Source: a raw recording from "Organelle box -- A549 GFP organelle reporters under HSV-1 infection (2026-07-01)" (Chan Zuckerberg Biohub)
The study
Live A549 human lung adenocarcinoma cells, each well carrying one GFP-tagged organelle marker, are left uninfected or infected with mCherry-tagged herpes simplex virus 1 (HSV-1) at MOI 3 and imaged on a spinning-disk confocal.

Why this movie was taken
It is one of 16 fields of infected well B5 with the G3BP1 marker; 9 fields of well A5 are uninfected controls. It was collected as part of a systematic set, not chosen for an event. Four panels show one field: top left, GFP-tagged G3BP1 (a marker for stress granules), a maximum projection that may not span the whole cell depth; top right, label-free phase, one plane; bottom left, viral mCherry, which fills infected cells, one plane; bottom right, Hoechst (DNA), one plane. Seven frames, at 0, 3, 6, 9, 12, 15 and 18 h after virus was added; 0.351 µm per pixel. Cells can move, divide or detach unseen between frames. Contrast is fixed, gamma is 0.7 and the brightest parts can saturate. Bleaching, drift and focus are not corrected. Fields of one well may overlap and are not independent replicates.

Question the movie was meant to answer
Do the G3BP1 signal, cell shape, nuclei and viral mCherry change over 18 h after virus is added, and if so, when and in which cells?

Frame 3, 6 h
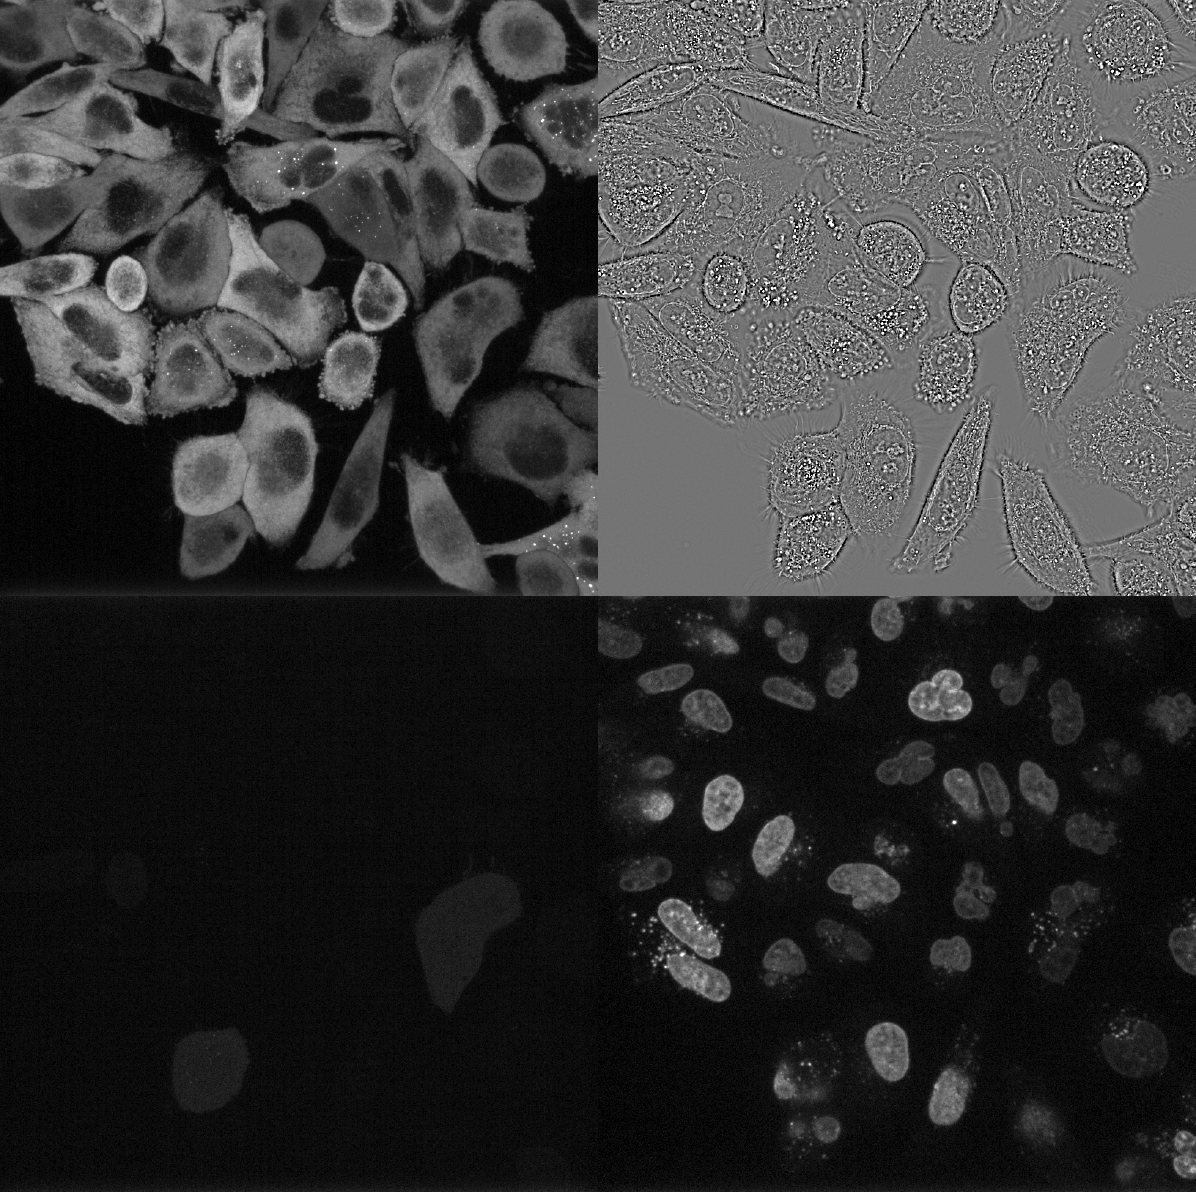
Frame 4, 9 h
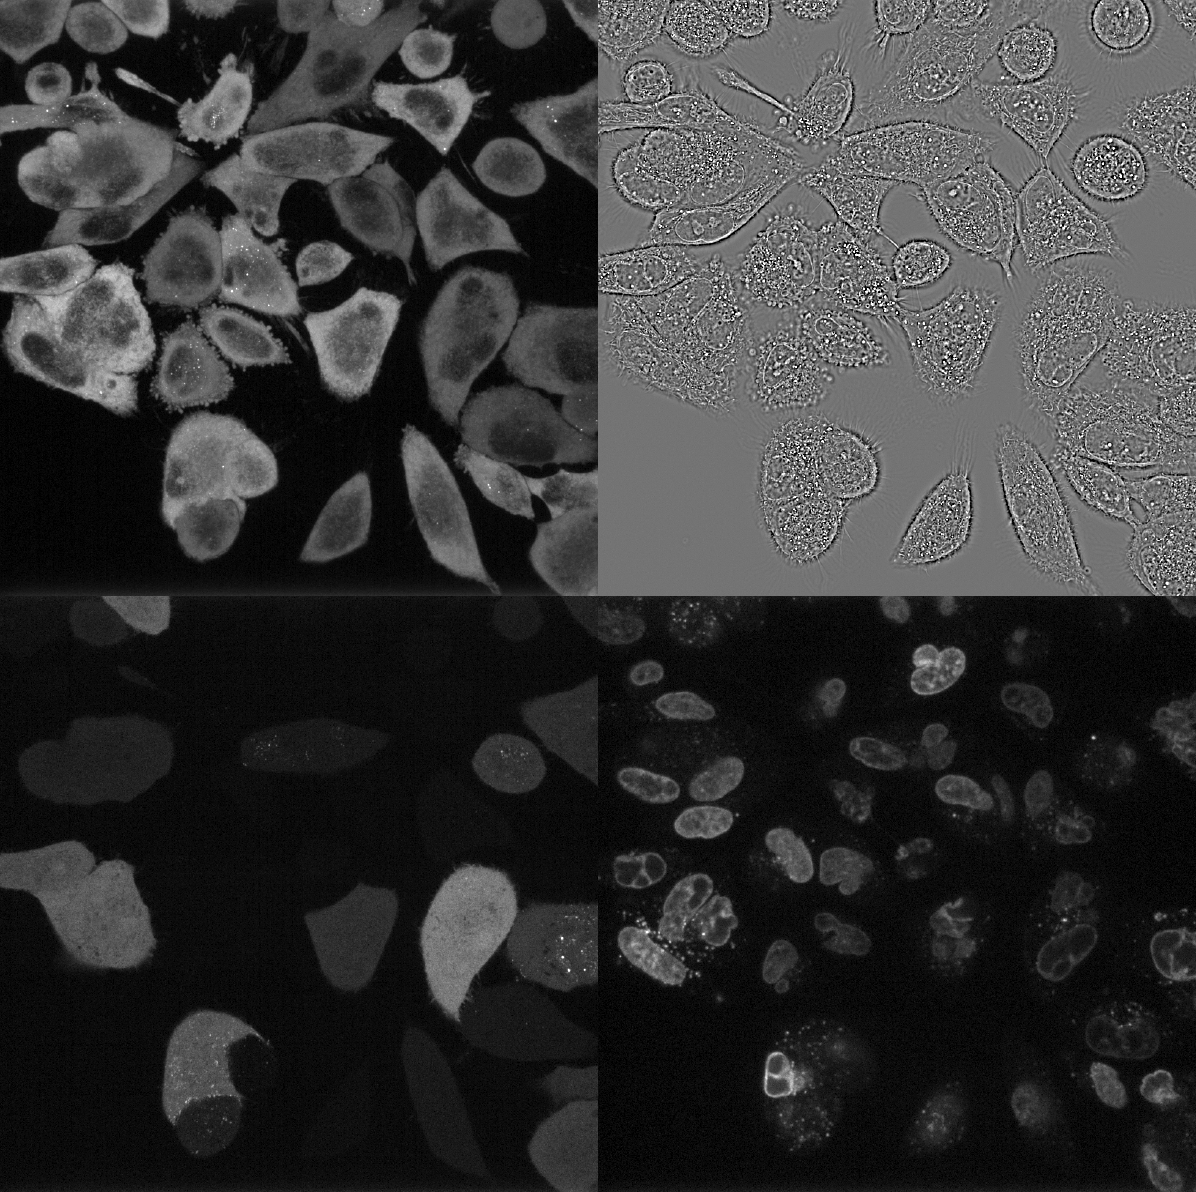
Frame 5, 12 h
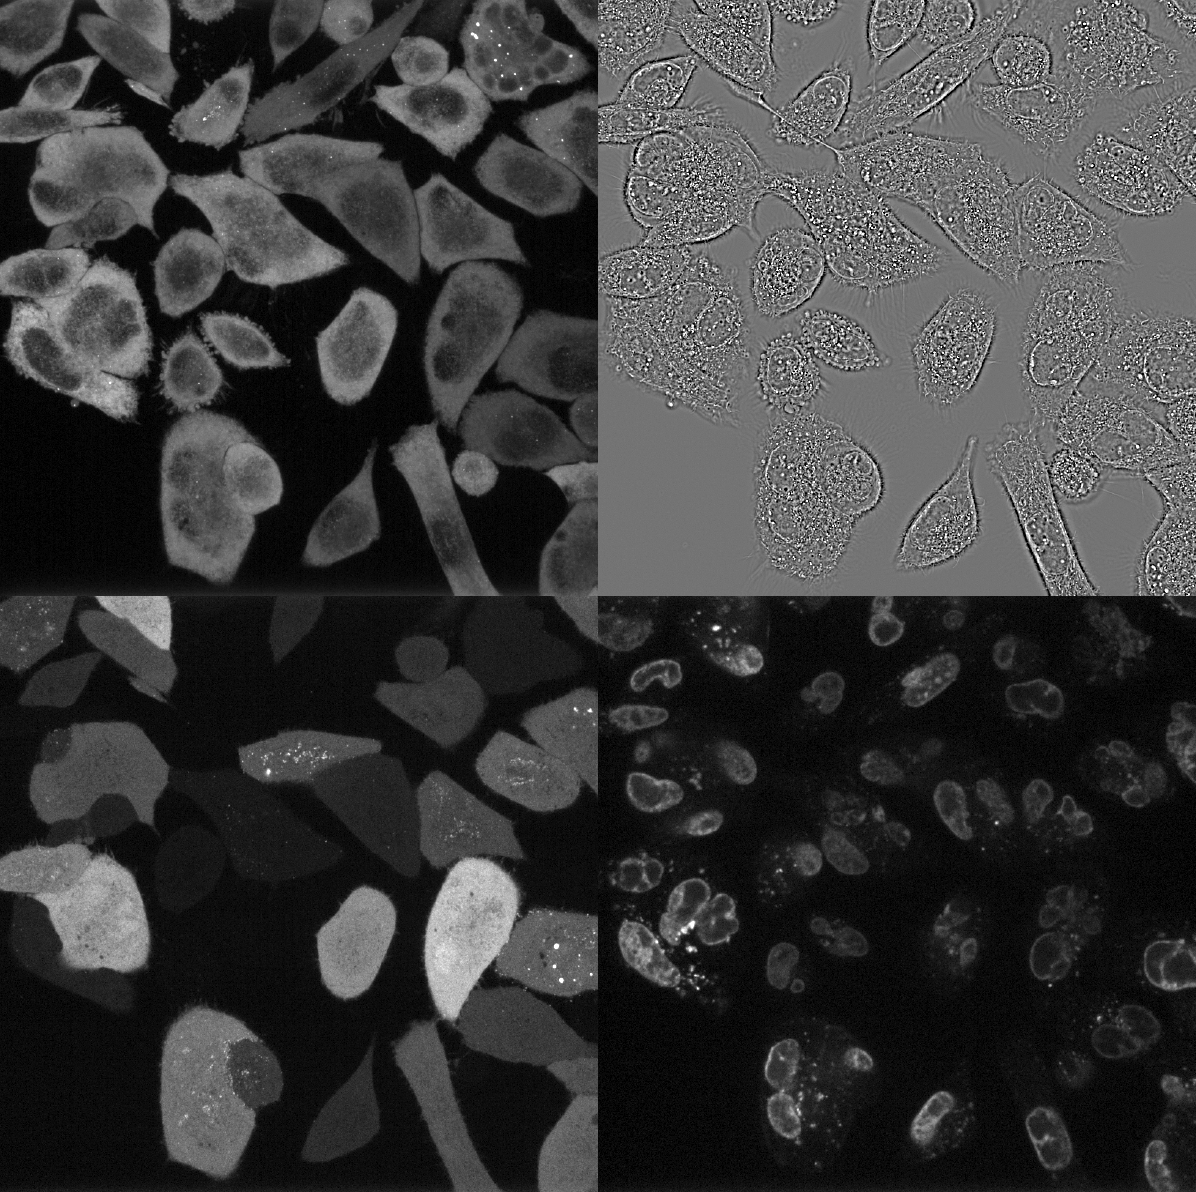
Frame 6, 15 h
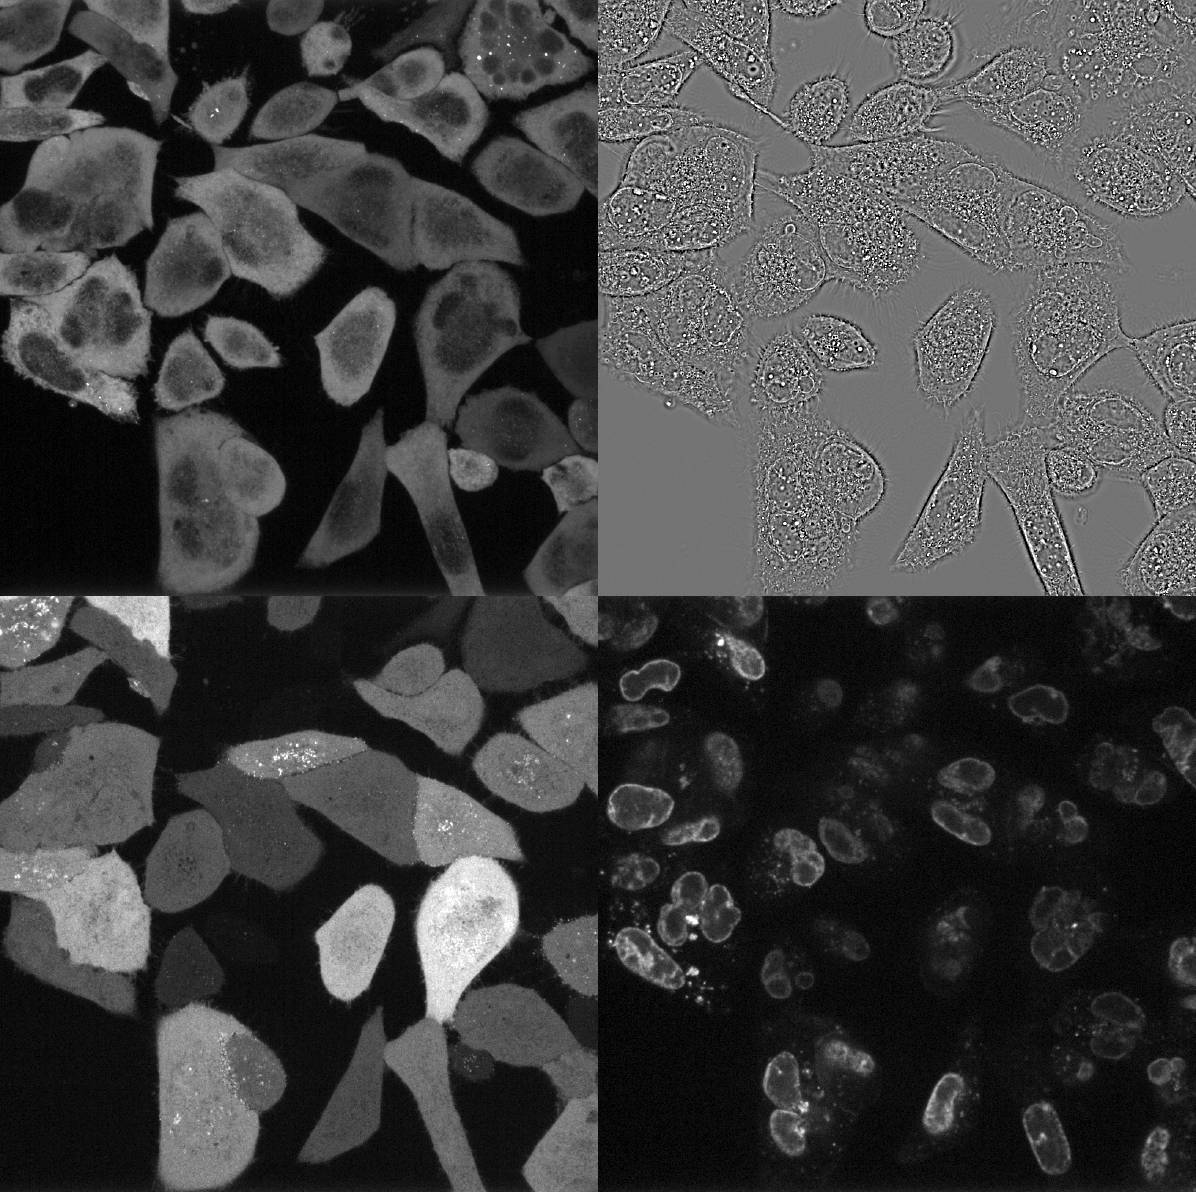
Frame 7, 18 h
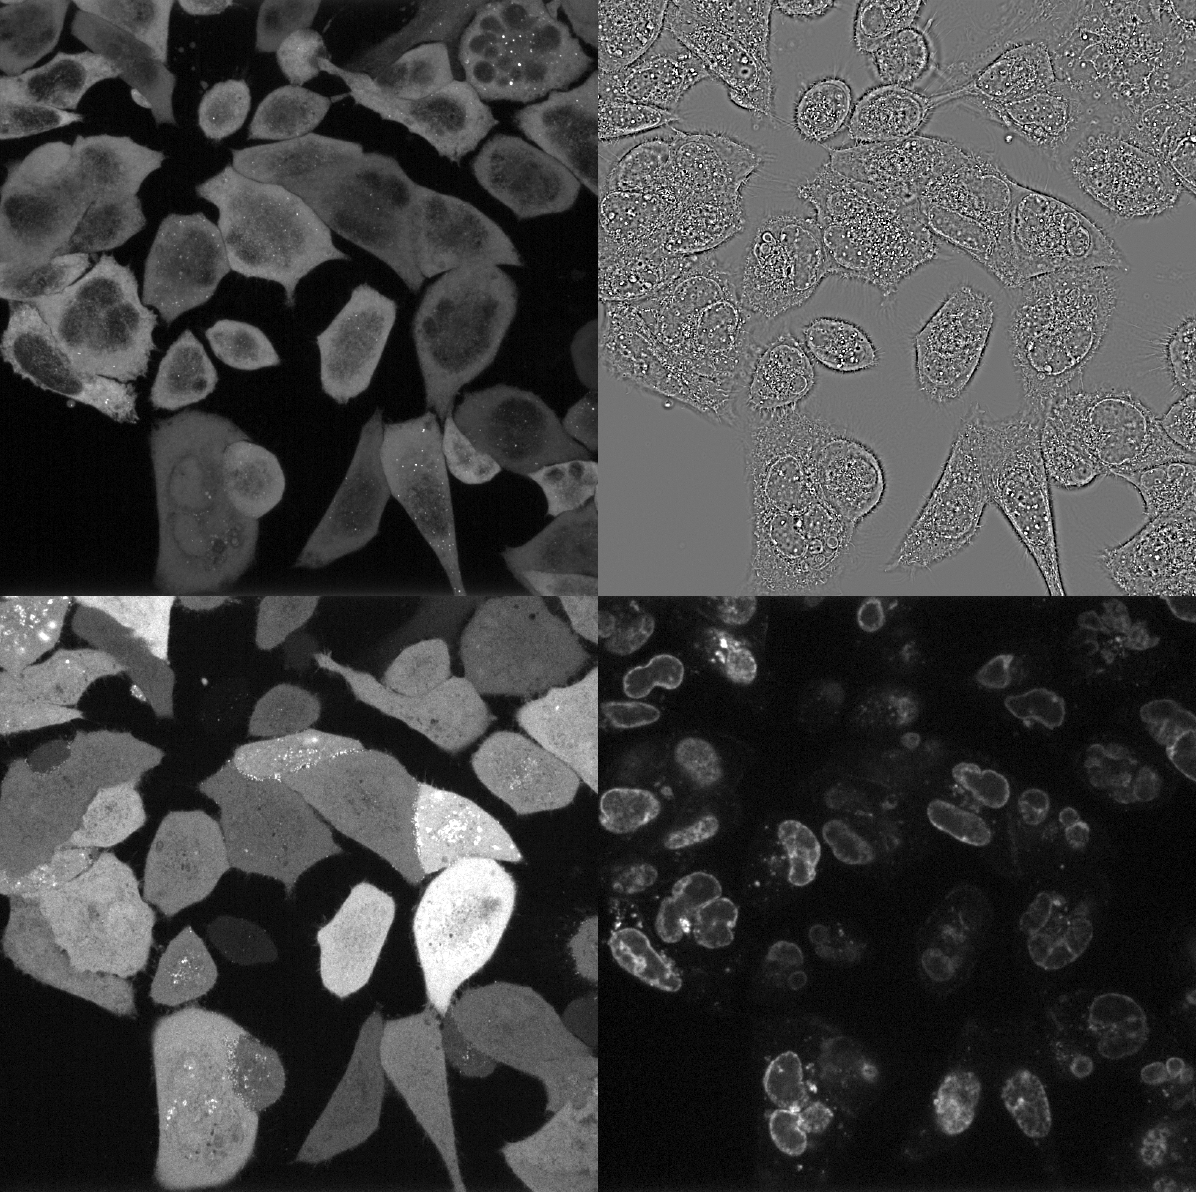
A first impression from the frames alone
G3BP1 loses its nuclear exclusion in one infected cell while the attached neighbour keeps it. Seen: between 15 and 18 h nuclear G3BP1 signal rises about 60-75% as cytoplasmic signal falls by roughly a quarter to two fifths, so the nuclei stop looking dark. mCherry persists and the attached neighbour keeps its pattern, which argues against focus or bleaching alone. Inference: late nuclear-envelope leakage, altered transport, or G3BP1 recruitment into the nucleus. Because this G3BP1 channel is a projection, signal above or below a flattening nucleus must be excluded.

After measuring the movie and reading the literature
Stress-granule protein fills nuclei in some infected cells
Late in herpes infection, four measured lung cells lost the dark nuclei normally seen with the tagged protein G3BP1, between frames 3 h apart, while four strongly or moderately infected cells measured for comparison did not; why this happens was not tested.

What could not be tested comes first: no transport reporter, raw z-stack, blot or RNA label was available, so the cause is open.

G3BP1 is normally cytoplasmic, and in the two uninfected fields opened its GFP tag leaves most nuclei dark (median ratio 0.18-0.27), apart from two uninspected nuclei at 3 h. The first reader saw one large infected cell whose nuclei stopped looking dark between 15 and 18 h. That is real. On linearised intensities its two measured nuclei nearly doubled (88 to 175, 87 to 161) while cytoplasm fell from 260 to 147; the ratio went from 0.35 to 1.09 and the attached neighbour stayed at 0.64. This excludes bleaching, focus or display scaling as the whole cause. The GFP panel is a maximum projection, which could raise apparent nuclear signal; the dark rim and nuclei brighter than adjacent cytoplasm make that unlikely, not impossible.

Four cells in three of four infected movies were measured reaching a ratio near 1: this one, two in B5_15 (0.37 to 0.97; 0.28 to 1.09) and one in B5_5 (0.64, 0.87, 1.02). A round fifth is visual only. A sixth rose partly over 6 h (0.12, 0.56, 0.71), so the change is not always abrupt. Four of four infected comparison cells did not reach equality, including brightly mCherry-positive ones. Cells were chosen by eye in one well, so no frequency follows.

Viral mCherry is retained in the four, which argues against an open plasma membrane, but it was nuclear beforehand and cannot report the nuclear barrier. Total projected GFP fell 22-29% in the two cells with usable masks, yet unchanged cells also lose about 10% per frame and the round cell lost 36% before its event. Smoothing is clear in the main cell's nuclei but not in B5_5 left. Pixel correlation with mCherry rose in two cells and did not in two.

Barrier failure is my first choice (about 40%), since HSV-1 can dilate nuclear pores. Release of G3BP1 by RNA loss (about 25%) is documented in A549 cells after RNase L activation, although many dotted cells keep dark nuclei. Cleavage to a small fluorescent fragment (about 20%) would explain diffusion and lost signal. The first reader's leakage or altered-transport idea is plausible and unproven.

No paper accompanies the record. Nine keyword searches found no report of this change live in HSV-1 infection; the ingredients are published.

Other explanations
1. Cytoplasmic mRNA loss (RNase L or vhs) frees G3BP1 to enter nuclei (about 25%). For: RNase L activation does this and makes small G3BP1 bodies in A549 cells; event cells have dots. Against: many dotted infected cells keep dark nuclei; in B5_5 the dots precede the change. The small mCherry gain after the event is not evidence: mCherry still rose across the event in B5_15 lower (310 to 405), and also levels off in an unchanged cell (190 to 197). 2. Cleavage releasing a small fluorescent fragment (about 20%). For: GFP distributes like mCherry, some total loss. Against: no evident blebbing or nuclear fragmentation; no blot. 3. Projection geometry or rounding (about 5%): three of the four cells stay spread, but the B5_15 top cell rounds up; the dark rim and nuclei brighter than the cytoplasm argue against it without excluding it. 4. Bleaching, focus or display (under 2%): neighbours unchanged. 5. Plasma-membrane rupture (under 5%): mCherry retained in the 4 measured cells.

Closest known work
Nearest opened: PMC9651596 (passages): same cell line and protein; RNase L activation by poly(I:C) moves G3BP1 and other RNA-binding proteins into nuclei in fixed cells. Left as new: the same direction of change in live HSV-1-infected A549 cells, cell by cell, ending near equality with partial signal loss. PMC6584977 (passages opened): wild-type HSV-1 widens nuclear pores to as much as 400 nm at 16 h in Vero cells, Us3-dependent; fixed electron microscopy, no cytoplasmic protein followed in the passages read. PMC6203436 (keyword search of the text without a match for G3BP; abstract): viral-endonuclease mRNA decay shifts RNA-binding proteins to the nucleus. Abstracts only: PMC7184752 (leaky nuclei in apoptosis), PMC3832613 (coxsackievirus cleaves G3BP1), PMC9773396 (parvovirus raises nuclear envelope permeability).

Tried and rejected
Automated nucleus/ring N/C as an event counter: rejected because rounded infected cells give ratios near 1 through projection. Merged-nucleus masks in the main cell: replaced by hand-placed regions. Automatic mask of the B5_15 top cell merged with its neighbour: discs used. The 45% GFP loss in the B5_15 lower cell is not relied on because its 12 h mask includes part of a neighbour. Discs that missed the B5_5 cell and part of a control at 12 h: discarded. Texture as a general signature: rejected, because it barely changed in B5_5 left (0.061 to 0.059). A stall in mCherry as a signature: rejected. Total GFP loss as a specific signature: weakened, since the round B5_15 cell lost 36% (1326k to 851k) in the interval before its nuclei filled, and unchanged cells also lose signal.

